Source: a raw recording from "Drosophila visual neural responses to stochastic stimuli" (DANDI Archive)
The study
The authors image neurons of the motion-detection circuit in the optic lobe of living fruit flies during visual stimulation. They alter ion channel expression in single cell types to ask how the timing of excitatory and inhibitory inputs sets the speed tuning of the direction-selective T4 and T5 cells. Mi1 is one of the excitatory inputs to T4 (light edges).

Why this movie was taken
It is one recording of many, from control flies and flies with a channel manipulation, collected to measure the visual responses of individual cell types. This female expresses the bacterial sodium channel NaChBac in Mi1. One two-photon panel (930 nm excitation) shows Mi1 axons with GCaMP6f, brighter when calcium rises. The clip is an excerpt, raw frames 3983-4762 of 11577, 4 averaged per frame: 195 frames, 0-59.69 s, about 0.31 s apart if the stated 13 Hz is right (a series header says 3 Hz, taken as an error). Contrast is fixed, with 1 px smoothing; bleaching is not corrected. Frames appear already motion-corrected, so black margins and jumps can occur. Horizontal stripes or uniform flicker are probably stray stimulus light. Stimulus content and timing, scale and orientation are not recorded; the clip was not chosen for its content.

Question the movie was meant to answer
Does calcium in Mi1 axons change during the session, and if so where, when and with what time course?

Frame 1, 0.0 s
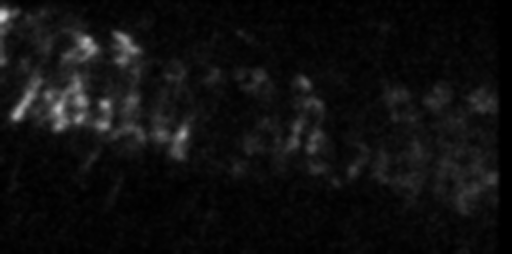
Mi1 neurons repeat once per visual column across the medulla, so each one samples a small patch of the fly's view. From other work, L1 and other lamina inputs drive Mi1. L1 releases glutamate, which inhibits Mi1 (inhibitory connection: PMC6079023), so the fall in L1 release when light increases lets Mi1 depolarise. Mi1 signals mostly with graded voltage; calcium then enters its terminals and acetylcholine excites T4 dendrites in layer M10. Here Mi1 also carries NaChBac, a voltage-gated sodium channel that opens on depolarisation and inactivates slowly. It could amplify or prolong depolarisations, or make them regenerative, shifting the timing of T4's excitation, but the direction is not certain: in Kenyon cells it lowered excitability instead (PMC12487611). GCaMP6f will report any resulting calcium changes, though not voltage itself.

At this moment the columns show unequal GCaMP6f signal: several arbors near one end of the row are bright, while those in the middle and at the far end are dim. The arbors form two rough tiers with fainter processes between them, as expected for Mi1's layered branches, probably M5 and M9–10, though orientation is unrecorded. The close-up holds one brighter slanted arbor in the inner tier and a few weak ones. One frame cannot separate higher calcium from stronger expression or better focus, so this is only a starting level; the dim columns may be at rest.

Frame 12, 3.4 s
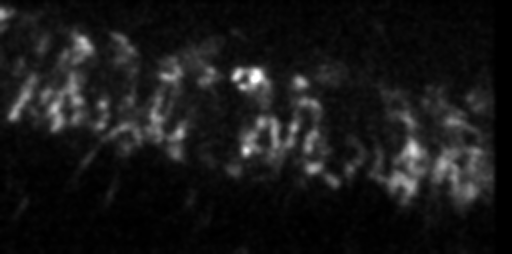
Individual Mi1 columns are raising and clearing calcium separately, so the dim arbors at the start were mostly at low calcium, not poorly labelled. In the middle of the row, a pair of outer terminals is bright by 0.6 s, back near its starting level at 1.8-2.2 s, and bright again at 2.8-3.4 s. The looped arbor in the other tier peaks instead at 2.2 s, when those terminals are dim, then fades only partly. They may belong to different Mi1 cells, or to one cell with compartmental calcium. The columns on either side behave differently from that pair: at 0.9 s each flares in both tiers at once. Far-end arbors flare at 1.2 s and again at 3.4 s. The initially bright end changes as much, its outer arbors losing most of their signal by 2.2-2.5 s and regaining it by 3.1 s.

Neighbouring structures hold their places but change out of step, which argues against movement as the main cause; the field-wide dimming at 1.8 s could be shared drive or focus. Local light increments probably depolarise each column. NaChBac could make these events larger or regenerative, or even spontaneous, but without stimulus timing or a control this is a guess.

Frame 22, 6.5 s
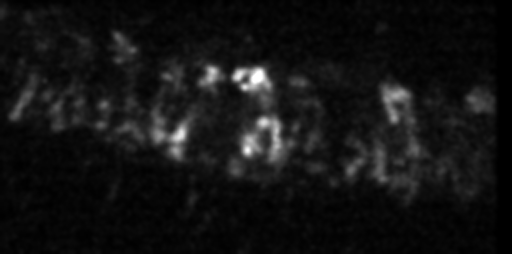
Brief flares in some Mi1 columns now sit beside one longer calcium event. In mid-row the paired outer terminals peak near 4.0 s, are still bright at 4.9 s, fall with the looped arbor by 5.5-5.8 s, and both are bright again by 6.2-6.5 s. This would fit one Mi1 cell, but the two parts were in opposite phase at 2.2 s, so two overlapping cells that share some drive remain possible. The faint process between the tiers strengthens with the loop rather than with the terminals.

The adjacent column brightens in both tiers between 4.3 and 4.9 s, stays high at 5.5 s while the mid-row arbors are low, then loses about half its rise by 6.5 s. Such opposite phases argue against focus or stray light and suggest separate inputs, probably light changes at neighbouring points in view. Rises take under about 0.6 s. GCaMP6f decay alone cannot explain the neighbour's longer event, because the paired terminals cleared faster; sustained light or slow NaChBac inactivation could.

The initially bright end dims between 3.7 and 4.9 s, just as this column rises, and its outer arbors stay low until 6.2 s. Its starting level was partly calcium too, and the two regions are perhaps driven by opposite light changes.

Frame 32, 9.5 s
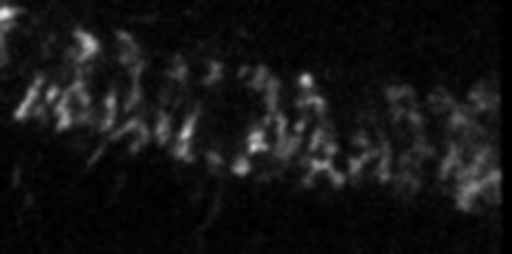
Calcium in the mid-row arbors comes apart in both directions, which favours two overlapping Mi1 cells over one acting together. The loop fades by 7.4 s and is lowest at 8.3 s, while the paired outer terminals stay bright until 8.6 s apart from a dip at 8.3 s; the loop then recovers by 9.2 s as the terminals fall. A branch that simply holds calcium longer, through slow NaChBac inactivation or slow clearance, would not first outlast the other part and then be outlasted by it.

Other columns do act as units. At 8.0 s the columns on either side brighten in both tiers and along the process between them, then largely fade by 8.6 s, which suggests depolarisation spreading along each axon, probably in response to local light. The adjacent terminal's longer event has meanwhile decayed, and the initially bright end regains calcium from 7.4 s, strongest in one column at 9.2 s. Arbors at the far end peak near 7.1 and 8.9 s, out of step with an outer arbor further in that is bright at 6.5 and 7.7-8.0 s.

Movement blurs 8.9 s, but the paired terminals are still low when other arbors are sharp at 9.2-9.5 s, so their fall is probably real.

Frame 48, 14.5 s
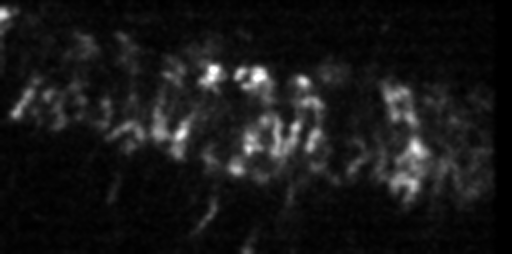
Most Mi1 columns pass through a shared low, then are driven again, and one longer event returns about 10 s after it first appeared. Calcium is low along the row from 10.2 to 10.8 s. By 11.1 s the paired outer terminals, the loop and its connecting process are all bright, and by 12.0 s they have faded. They then separate: the loop climbs from 12.3 s while the terminals stay low until flares at 13.2 and 14.2 s. Two overlapping cells with partly shared drive explain this better than one cell. The column with a single outer terminal, by contrast, rises in terminal, arch and inner branches together at 12.3, 13.2 and 14.5 s. Clearance within about 0.9 s excludes a plateau of seconds, but the plateaus above 100 ms that NaChBac gives other neurons (PMC12487611) could hide within these samples.

The terminal on the other side of the pair, with its long event near 4.9 s, rises again at 14.2-14.5 s. A repeating stimulus could do this, though one return may be chance.

Further along, a column brightens in both tiers at 12.0 s, fades, then brightens mainly in its outer tier at 13.5 s and in both by 14.5 s. Two cells may overlap there as well.

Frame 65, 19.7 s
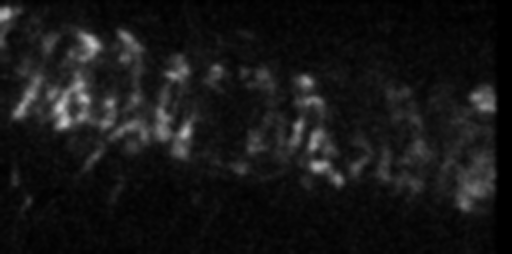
Mi1 columns produce calcium events of different lengths, so NaChBac does not impose one fixed plateau here. The paired outer terminals do not hold a plateau but flare about every second, at 14.2, 15.4 and 16.3 s, losing around half their rise between flares; they are low by 17.2 s, flare again at 18.5 s and are near rest by 19.4 s. The loop instead declines steadily from 14.5 to 16.0 s and joins only the 16.3 and 18.5 s flares, again as two cells with partly shared drive would. Repeated inputs merged by GCaMP6f decay can therefore look like a long event.

The adjacent outer terminal has a truly longer one: it peaks at 15.1 s, declines to near rest by 17.2 s, as it did after 4.9 s, and joins neither later flare, so it belongs to another cell. The next column peaks in both tiers around 15.1 s, slightly later in its rise, as also happened near 5 s. The single-terminal column is dim at 15.4 and 18.8 s and brighter at 17.2 and 19.7 s, but shares the 16.3 s flare, so it is not simply opposite.

The initially bright end is mostly quiet while these columns are active, then two of its columns brighten in both tiers by 19.7 s.

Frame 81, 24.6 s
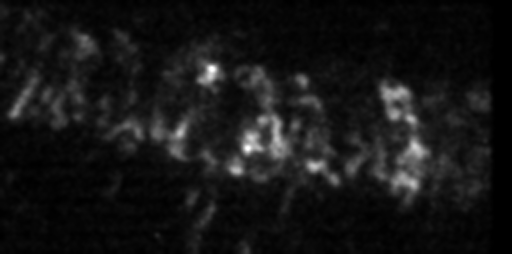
Most Mi1 columns lose calcium together, then the longer events return, again about 10 s after the last. From 19.7 to 21.2 s arbors dim along most of the row yet remain recognisable, while those at the two ends stay relatively bright to 20.9 s. A similar low came at 10.2-10.8 s, so a shared fall in excitatory drive, probably tied to a repeating stimulus, is more likely than lost focus alone. The paired outer terminals then flare at 22.2 s, drop by 23.1 s and flare again at 23.4 s. The next outer terminal is brighter at 23.1 s and climbs through 24.3-24.6 s, as it did near 4.6 and 14.5 s, so the two cells receive different input.

By 24.6 s the loop and connecting process are bright while the paired terminals are dim. The process follows the loop, so these are probably parts of a different Mi1 cell from the terminals; the single-terminal column shows what one cell looks like, flaring in all its parts at 23.4 and 24.0 s. Further along, a column is bright mainly in its outer tier at 22.2 and 23.7 s, but in both at 23.1 and 24.6 s, as two overlapping cells could be. Small plane shifts may exaggerate these alternations, but the loop was weak at 23.1 s in a similar alignment, so its later rise is probably real calcium.

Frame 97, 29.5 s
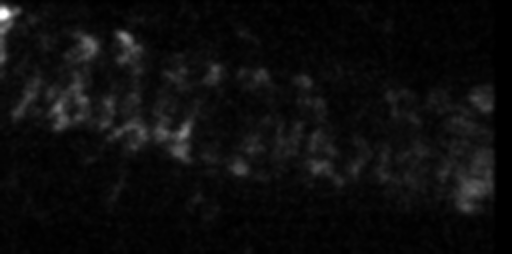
The paired outer terminals make two separate calcium events while the adjacent Mi1 column holds one long one. The terminals are bright from 24.9 to 25.8 s, near rest at 26.8 s, flare again at 27.4 s and are low by 28.3-28.6 s. The loop peaks at 24.6-24.9 s, falls more slowly than the terminals to 26.5 s, and scarcely joins their second flare. Neither part reliably outlasts the other, as expected if two Mi1 cells overlap rather than if one holds calcium longer in its outer branches. Movement blurs 27.1 s, but the sharper frames on either side show both the low and the flare.

The adjacent outer terminal stays high from 24.9 to 26.5 s, then decays slowly until 28.3 s. This is its third such event at about 10 s intervals, and a periodic stimulus now looks likely. Sustained input could set its length, with slow NaChBac inactivation possibly adding to it. A column further along goes from bright in both tiers at 24.6 s to mainly its outer tier at 28.0-28.6 s.

Outer arbors at the initially bright end are nearly silent during the long event and recover from 28.3 s. By 29.5 s the middle columns are quiet again, at a similar interval after the low of 20.3-21.5 s.

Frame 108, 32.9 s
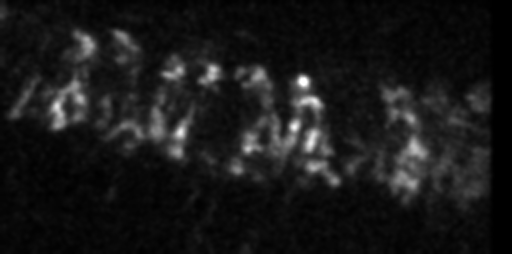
Two neighbouring Mi1 cells now take turns, which fits separate light inputs to adjacent columns. Calcium in the single outer terminal, arched process and inner branches of one rises together at 29.8, 31.7 and 32.9 s. The paired outer terminals next to it flare at 30.5-30.8 and 32.0-32.3 s, as that cell falls. Focus or stray light would hardly produce this alternation. Inhibition by light in a column's surround, described for several medulla neurons (PMC13211874), could sharpen it, but so few turns may be chance. The strong repeats, about 1.2-1.9 s apart, show that any NaChBac inactivation does not prevent another large calcium rise, though sampling may miss faster events.

The loop and its connecting process keep their own time. They are weak in the paired terminals' first flare, peak at 31.1 s as those terminals fade, then join them at 32.0 s. This fits a second Mi1 cell receiving part of the same drive better than layers of one cell; small plane shifts may contribute.

A further column goes from both tiers at 30.2 s to mainly outer at 30.8 s, then regains both by 32.9 s, so the quiet at 29.5 s was temporary.

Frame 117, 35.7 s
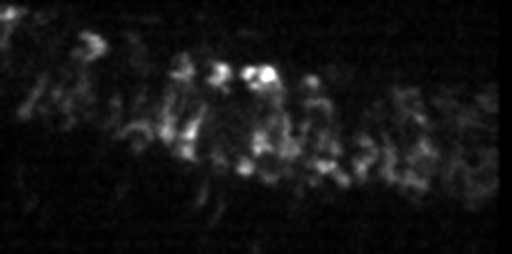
Two neighbouring mid-row Mi1 cells mostly keep taking turns, while the longer events beside them return a fourth time. The single-terminal cell still holds calcium at 33.8 s while the paired terminals are low; these flare at 34.5 s, when the single terminal is still partly raised, then the single terminal and its arch return at 35.1 s, and the paired terminals flare again at 35.7 s. Flares about 1.2 s apart again show that NaChBac does not lock this cell up for seconds.

The loop is bright with the paired terminals at 34.5 s but peaks again at 35.4 s, between their two flares, so it continues to look like another cell. A further column is ahead in its outer tier at 34.5 s and bright in both by 34.8 s; blur at 33.2 s shows the plane moves, so a lead of one sample means little.

The outer terminals on the other side of the pair brighten in order, the nearer by 34.8 s and the next at 35.1-35.4 s. The same order came near 5, 15 and 25 s, so it is unlikely to be chance. Light shifting across columns, or a slower response in the second column, could produce it. As in those earlier events, activity falls at the initially bright end as these columns rise.

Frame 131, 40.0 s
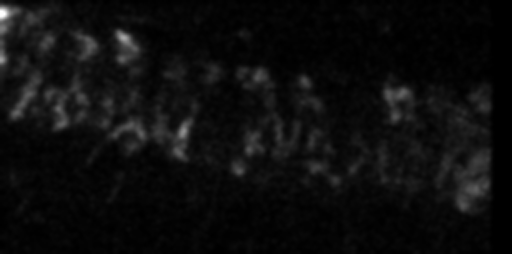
The two mid-row Mi1 neighbours still alternate, but their events overlap, so their calcium is not strictly exclusive. Both are low at 37.8 s. The paired terminals flare at 38.5 s, the single terminal with its arch and inner branches at 39.1 s, and the paired terminals again at 39.4 s while the neighbour is still partly raised. Independent or partly shared light inputs suffice, and surround inhibition is not required.

The loop and connecting process are weak when the paired terminals first flare, peak at 39.1 s when those terminals are down, and fall as they flare again; all are low by 40.0 s. Slow calcium entry into inner branches would not reverse like this, so the loop is probably another Mi1 cell. It was visible in a similar alignment at 35.7 s, so a plane shift alone is unlikely.

The next outer terminal on the other side fades gradually from 35.4 s to a low at 37.8 s, then fades again from a small rise at 38.5 s. Its long decay resembles those after 4.9, 15.1 and 25.8 s, so it is a regular feature of this column's response.

By 40.0 s the middle is quiet, about 10 s after the last low, while a column further along keeps some signal mainly in its outer tier and arbors at both ends stay modestly active.

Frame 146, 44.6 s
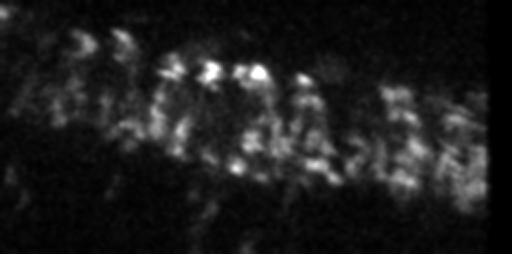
A broad group of Mi1 columns loads with calcium between 44.0 and 44.6 s, in both tiers from mid-row to the far end, after sparser activity earlier. Motion blurs 43.7 s, but at 44.0 s the arbors are sharp and nearly all low; the paired and single terminals rise by 44.3 s and most other columns within the next sample. At the initially bright end the outer arbors join while the inner ones stay weak, so shared excitatory drive, perhaps a larger patch of light, is likelier than uniform stray light. The adjacent terminal and the next column fire together here, about 10 s after their last long rise.

Before that, the paired terminals flare at 40.9 s with a weak loop. The single-terminal cell and the far columns flare at 41.2 s. At 42.5 s the loop and connecting process are bright with the single-terminal cell while the paired terminals are dim, and at 43.1 s the terminals are bright and the loop weak. Two overlapping cells explain this most simply, with plane shifts adding some contrast, since fine fibres beyond the loop tier also change.

Mi1 arbors end at M10, so if those fibres lead to Mi1 cell bodies, the loop side faces the cortex. The "outer" terminals would then be M9-10, nearest T4.

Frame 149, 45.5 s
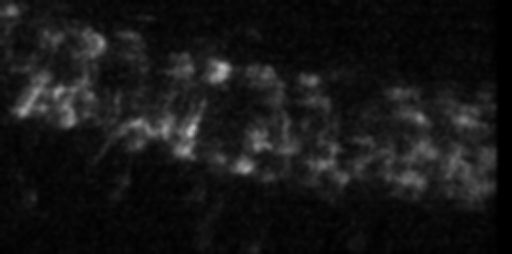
The broad group of Mi1 columns is now clearing calcium together, so its shared excitatory drive has probably ended or adapted; in other work Mi1's response to light onset is a transient followed by a lower plateau (PMC13211874). The paired terminals fall from their peak at 44.6 s to near rest by 45.5 s, and columns toward the far end lose about half their signal in both tiers. The adjacent outer terminal declines more slowly, as it did after its earlier long events. Decay over roughly 0.6-0.9 s fits calcium extrusion plus GCaMP6f's own off-rate. It leaves no room for a NaChBac plateau of seconds, though one of a few hundred milliseconds would not show.

The paired terminals lose more signal than the loop, consistent with two separate cells.

At the initially bright end, a slanted inner arbor brightens from 44.9 s, peaks at 45.2 s and stays up, and one column's outer arbors hold their level while the middle falls. This suggests separate local input there rather than bleaching or stray light. A small plane shift probably adds to the final dimming. It also shows a thin fibre leaving the inner tier on the loop side, modest support for the cortex lying there if it is a Mi1 neurite.

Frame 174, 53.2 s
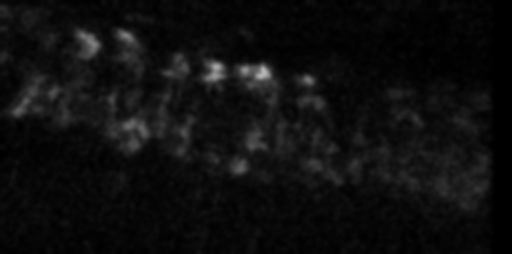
Mi1 columns are again loading and clearing calcium in separate groups, probably as their inputs change. The paired terminals flare at 46.5, 48.9, 51.4 and 52.9 s and are near rest at 48.0 and 50.8 s, when two outer arbors at the initially bright end are bright. The single-terminal neighbour flares through its arch and inner branches at 50.8 s, out of step with the paired terminals, but more strongly at 51.4 s, together with them. The nearest terminal on the other side joins near 49.2 and 52.9 s but not at 46.5 or 51.4 s. Drive is therefore partly shared rather than in fixed alternation. Most of the middle is low at 49.8-50.5 s, about 10 s after the low at 40.0 s.

The loop and its continuous connecting process have their own peaks. They are at their brightest at 48.6 s, just before the paired terminals peak, and bright again at 52.0-52.3 s as the terminals fade; they stay low at 46.5 and 51.4 s, when the terminals flare. This again favours a separate Mi1 cell overlapping the paired terminals over one cell with layer-dependent calcium.

By 53.2 s the far end is dim in both tiers, while outer arbors at the initially bright end keep some signal. Lower drive probably explains this, with some loss of focus.

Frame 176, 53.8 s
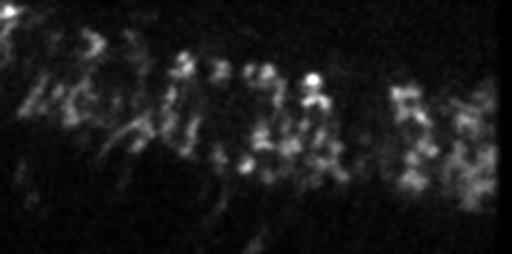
Many Mi1 columns depolarise almost together, loading calcium through their full depth. Signal is very low along nearly the whole row at 53.5 s; by 53.8 s the single-terminal cell has flared in its terminal, arch and inner branches, a far-end column has lit in both tiers, and the loop and the column beyond the paired terminals' nearest neighbour have brightened. Most of the rise fits within one 0.3 s sample, too short to rank the layers. The far end was therefore still responsive when dim at 53.2 s.

A larger light increment probably drove these cells together, as may have happened at 44.6 s, and NaChBac might steepen the rise. The paired terminals only regain their 53.2 s level, their nearest neighbour stays below it, and the space between the single-terminal and far-end columns stays dark, so stray light or refocusing cannot explain everything. Yet fine fibres appear beyond the loop tier and the arbors were less well aligned at 53.5 s, so a plane shift probably exaggerates the contrast; the fibres' course again modestly supports cortex on that side.

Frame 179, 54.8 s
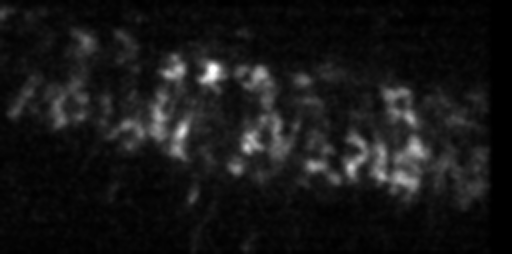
Excitation now seems to pass from one Mi1 column to the next along the middle of the row. The single-terminal cell is already clearing calcium at 54.2 s as the paired terminals peak; their nearest neighbour flares at 54.5 s and is higher at 54.8 s, when the next column brightens again in both tiers. The last two have risen in this order, or together, near 5, 15, 25, 35 and 44.6 s, so their part is not chance and probably follows a stimulus that repeats about every 10 s. The single-terminal and paired flares do not return at one fixed point in that cycle, so the four-step sweep may be coincidence. A light edge moving across the view could order the columns, each cell answering its own point, and offset inputs like these are what T4 compares; unequal response delays could too.

The loop strengthens again only as the paired terminals fade, as a separate cell would, and inner branches appear in the formerly dark gap. Both may be real calcium rises, but changed fine fibres suggest a plane shift contributes. The single-terminal cell's fall within about 0.6 s excludes a plateau of seconds, but not the shorter ones NaChBac is known to produce.

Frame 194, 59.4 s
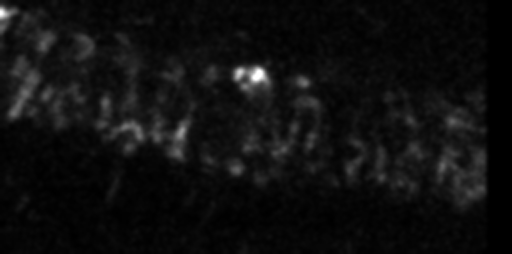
The Mi1 columns largely clear calcium, then a non-contiguous set depolarises again. The middle of the row fades from 55.7 s and its outer terminals are low by 57.8 s, the nearest neighbour of the paired terminals decaying slowly after its latest long event. At 57.2 s a far-end column re-flares through both tiers, while one outer arbor at the initially bright end flares too. By 58.5 s the paired terminals, the whole single-terminal cell and a column beyond the paired terminals' nearest neighbour are bright, yet that neighbour stays dim. Skipping it fits separate inputs, and argues against one edge crossing every column. The single-terminal cell has mostly cleared by 59.4 s, but the paired terminals remain high, so clearance differs between cells or their inputs do.

The loop and connecting process outlast the paired terminals at 56.6-57.8 s, then weaken as those terminals flare. Nearby inner branches hold their shape, so focus is an unlikely sole cause. Two overlapping Mi1 cells remain the simplest reading. Strong responses persist to the end of the clip, without a lasting NaChBac-locked state.

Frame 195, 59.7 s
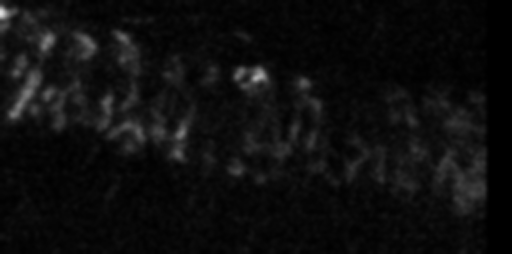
The paired terminals are now clearing calcium too: they lose much of their signal within this single 0.3 s sample, while nearby inner branches keep their shape. Their high calcium at 59.4 s was therefore a delay relative to the single-terminal neighbour, more likely a later end to their input than a lasting NaChBac plateau. At the initially bright end, neighbouring columns strengthen mainly in their outer branches. That may be fresh local excitation, but fine fibres also change, so a small plane shift could contribute, and no later frame can confirm it. The middle of the row is entering another low, about 10 s after the one near 50 s.

Over the minute, then, Mi1 calcium changes on two time courses. Many columns flare irregularly, usually losing half their signal within about 0.6 s, and a few, such as the paired terminals' nearest neighbour, also rise every 10 s and decay over seconds. The regular part probably follows a repeating stimulus. The irregular flares could be patchy light input or depolarisations made regenerative by NaChBac; without stimulus timing or a matched control fly, these cannot be separated.

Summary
Mi1 neurons repeat once per visual column. From other work, lamina inputs depolarise Mi1 to light increments, calcium enters its terminals, and acetylcholine excites T4 in M10. GCaMP6f reports that calcium.

Here Mi1 calcium followed two time courses. Brief flares came irregularly and largely column by column: the paired terminals flared about every 2 s (0.9-3.7 s apart), often out of step with their single-terminal neighbour. On top of this, some columns followed a cycle of about 10 s. The paired terminals' nearest neighbour rose near 4.9, 15.1, 25, 35, 44.6 and 55 s and then decayed slowly, part of the initially bright end tended to fall as it rose, and the middle of the row was low near 10.5, 20.5, 29.5, 40, 50 and 59.7 s. Many columns loaded nearly together at 44.6 and 53.8 s.

The 10 s cycle is probably the stimulus, since three clips from other flies share it. The flares may be patchy light input or intrinsic depolarisations helped by NaChBac. No state locked for many seconds appeared.

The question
Partly answered. Calcium in Mi1 axons clearly changes throughout the minute, along the whole row and in both layers. Frames at 0.0, 14.5, 35.7, 53.2 and 59.7 s show different active columns. Flares rise within 0.3-0.6 s and typically lose half their signal in about 0.6 s; apparent longer events in the paired terminals (14.2-16.3 s; 24.9-28.0 s) are successive flares. The neighbour's long events stay high for 1-2 s and decay over about 2 s or more. Its signal resembles itself 10 s later (correlation 0.75), whereas the paired terminals' hardly does (about 0.1). The 0.3 s sampling and GCaMP6f kinetics limit these times, and would hide the plateaus above 100 ms that NaChBac gives other neurons (PMC12487611). Without stimulus timing neither latency nor NaChBac's effect can be measured; the one control clip available lacks the 10 s cycle, so it was probably recorded under a different stimulus and is not a matched comparison.

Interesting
1. The paired terminals and the loop below them are probably two overlapping Mi1 cells, not layers of one. The loop was weak with bright terminals at 38.5 s and the reverse held at 42.5 s; over the clip their signals correlate at only 0.5, against about 0.85 between outer and inner parts of the single-terminal cell. Moderate confidence, since layer-specific calcium handling or plane shifts could contribute. Test with sparse labelling, a structural marker and fast volume imaging.

2. Some columns repeat every 10 s in a set order: the paired terminals' nearest neighbour usually rises just before the next column (34.8, then 35.1-35.4 s), although they rose together at 44.6 s. A periodic stimulus is likely; related work on Mi1 used 5 s light and 5 s dark flashes (PMC13211874), but what was shown here is unknown. A moving edge or unequal response delays could set the order. Log the stimulus and map receptive fields.

3. The irregular flares do not repeat with the cycle. Another NaChBac fly shows similar ones, but a further NaChBac fly mostly shows the slow cycle alone, so the channel does not by itself predict them. Low confidence in any cause. Record in darkness and under identical repeated noise in NaChBac and control flies, with voltage imaging and measured channel expression.

